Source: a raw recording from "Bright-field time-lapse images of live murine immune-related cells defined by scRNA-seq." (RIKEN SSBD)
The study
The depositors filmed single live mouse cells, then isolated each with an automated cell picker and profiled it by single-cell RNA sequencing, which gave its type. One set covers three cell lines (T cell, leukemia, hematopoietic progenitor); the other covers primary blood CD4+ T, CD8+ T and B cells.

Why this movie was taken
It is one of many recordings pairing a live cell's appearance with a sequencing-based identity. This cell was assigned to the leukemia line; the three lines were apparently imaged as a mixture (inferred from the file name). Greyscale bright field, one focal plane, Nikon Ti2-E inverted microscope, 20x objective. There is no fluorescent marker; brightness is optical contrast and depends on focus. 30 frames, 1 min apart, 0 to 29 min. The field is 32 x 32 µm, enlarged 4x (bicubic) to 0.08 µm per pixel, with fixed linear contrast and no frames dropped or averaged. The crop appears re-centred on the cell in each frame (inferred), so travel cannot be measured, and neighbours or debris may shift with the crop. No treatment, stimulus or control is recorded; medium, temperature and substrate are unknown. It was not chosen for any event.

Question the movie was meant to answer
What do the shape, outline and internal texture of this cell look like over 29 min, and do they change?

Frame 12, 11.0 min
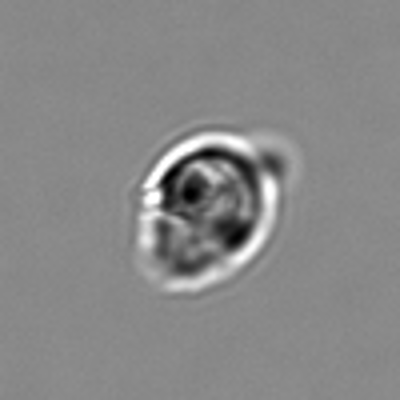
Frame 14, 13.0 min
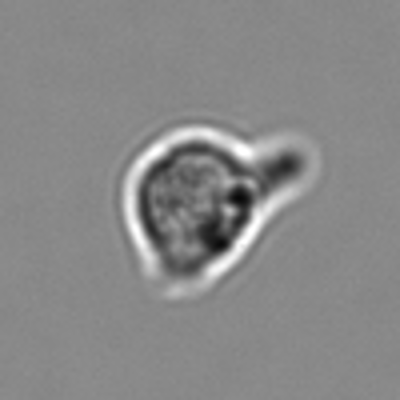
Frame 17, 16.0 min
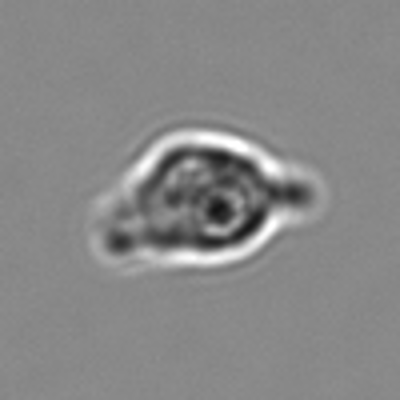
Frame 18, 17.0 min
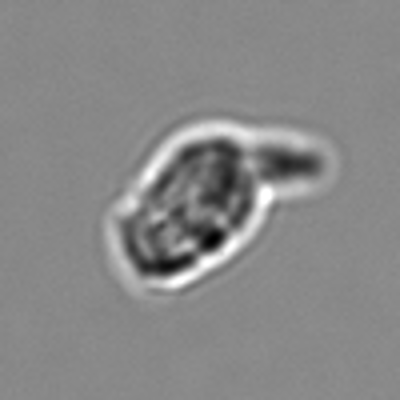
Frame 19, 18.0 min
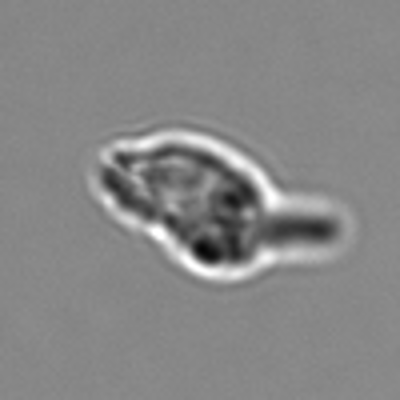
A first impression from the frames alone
Creases left in the front when the cell compacts may mark where the next protrusion comes out. Seen: three compact shapes carry a sharp break at or near the front, and the next frame shows new protrusion at nearly the same place on the cell. The cleft with an inward line at 11 min is followed at 12 min by a ragged sheet spreading from beside it. The nick at 15 min is followed at 16 min by a pale lobe on that side. The seam at 20 min is followed at 21 min by a low bulge and an interrupted outline there. The notes treat each crease as a passing fold. Inference: the crease could be stored membrane that unfolds, or a local gap in the cortex where a bleb or actin protrusion starts, so front position would be remembered through rounding although the front looks erased. A partial counterexample is 24-25 min, where the point becomes the concave margin between two new protrusions. Three cases at 1 min sampling are few, and creases and protrusions may share the front pole simply because the cell is polarised.

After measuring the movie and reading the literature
No proof front creases predict the next protrusion
In one leukemia cell, creases show at the front in four frames, but too few to test alone, and across all 29 frame pairs breaks in the outline predict the next bulge no better than knowing which end is the front.

What cannot be tested comes first. One cell gives three claimed creases, four with 24 min. Three pairs cannot reach p below 1/6 by shuffling, bright field shows neither membrane stores nor cortex, and one frame a minute cannot show whether crease or protrusion came first.

The cell keeps a stubby tail and forms and loses protrusions mainly at the other end: the deepest outline break lies within 80 degrees of the front in 27 of 30 frames, the largest next growth in 22 of 29. All four creases are real, at 144, 190, 232 and about 194 degrees from the tail, well beyond noise. No averaging or projection was applied, and enlargement or re-centring would not create them; a single focal plane may hide others.

Some measurements favour the first reader. The three pairs are close: 34, 14 and 2 degrees by eye, and 14 degrees against 41 for random frames by the automatic peak (p = 0.056). Here the crease beats simply guessing 'opposite the tail' on two of three measures. Growth after creased frames is large in 3 of 4, though that is not significant (about p = 0.1) and says nothing about position.

Others do not. The events were chosen after seeing the outcome. At 15 min there are two breaks; the outline grows at one and retracts at the other, and the rim between is already stepped outward. At 11 min growth is larger beside the cleft, at 20 min slight at the seam, and the 24 min point ends between two lobes. Across 29 frame pairs, the deepest break predicts the next protrusion no better than shuffled pairs (42 vs 39 degrees, p = 0.74) and worse than guessing the front (31 degrees). The strongest breaks, a narrow-fold detector and tail jitter agree. These tests concern outline breaks in general: only two of the four visible creases rank among the strongest, so a special role for rare folds remains open.

Focus bias is not a good full account: creased frames are among the six sharpest, but fold strength does not follow sharpness. Of five other movies, two show crease-like features by eye; none has a tail, so coupling is untested there.

My reading, partly inferred and limited to this cell, is that creases border retracting or emerging lobes and share the front because the cell is polarised. The nearest opened paper, PMC5532237, already reports blebs favouring concave regions in Dictyostelium; others describe invaginations at bleb bases and ordered pseudopod sites. The record is silent and no source paper was found.

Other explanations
1. Crease is stored membrane or a cortex gap that seeds the next lobe (about 10%). For: 3 close pairs, large growth after 3 of 4, precedent in other cells. Against: post-hoc choice, second 15 min crease retracts, 24 min point ends between two lobes, no link over 29 pairs. Mechanism wholly untested.
2. Crease is the edge of a protrusion already under way (about 40%, counted inside the best explanation). For: stepped rim at 15 min, pale bulge beside the 11 min cleft. Against: 1 min sampling cannot show order.
3. Focus or detection bias as the whole account (about 7%). For: sharpness and small area go together (rho -0.85) and all four creased frames are among the six sharpest. Against: fold strength does not follow sharpness (rho 0.08, p = 0.67) or area (rho -0.16, p = 0.40).
4. Display, cropping or codec artefact making the creases (<2%). No frame averaging or projection; bicubic enlargement smooths and does not invent a break changing from frame to frame. Re-centring shifts the whole cell, not its outline. One focal plane can hide an out-of-plane lobe or fold, so absence is weaker than presence.
Lab-frame significance (2 of 3 measures) vanishes in the tail frame and is explained, by inference, by the slowly turning axis.

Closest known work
NEAREST OPENED: PMC5532237 (passages): Dictyostelium blebs form preferentially from concave regions, often on the flanks of pseudopods; geometry predicts bleb sites in rounded cells under high resistance. Same: contour shape predicts protrusion site. Differs: chemotaxing amoebae, modelled and measured. Left as new here: only an untested possibility in one tailed leukemia cell.
PMC13213987 (passages opened): invaginations form de novo at the bleb base DURING expansion; cites earlier work that existing invaginations unfold. Supports the reverse order. Differs: labelled, sub-bleb scale.
PMC9337749 (review, passages opened): says bleb growth depends on unfolding invaginations (Goudarzi 2017; original PMC5939956 could not be opened).
PMC2668753 (passages opened): Dictyostelium split pseudopods emerge about 55-60 deg from the previous one, with ruffles at its base first. Differs: no crease.
PMC7877599 (search abstract only): about 20 s memory of the last pseudopod position, shorter than 1 min sampling.
PMC4807848, PMC5575107 (search abstracts only): rounded or phagocytic cells hold excess surface as bleb-like protrusions or wrinkles.

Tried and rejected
Morphological opening did not isolate the tail, so tips were read by hand. Two scripts crashed on an empty dim-rim frame; a check replaces them. Lab-frame test confounded by the turning axis. Narrow-fold detector: did not isolate visible creases. Focus bias as the likely cause, in my first draft: lowered after fold strength proved unrelated to sharpness. Claim that four other movies lack creases: corrected after HPC frame 2. Crease measurement in other movies: not attempted, no axis.

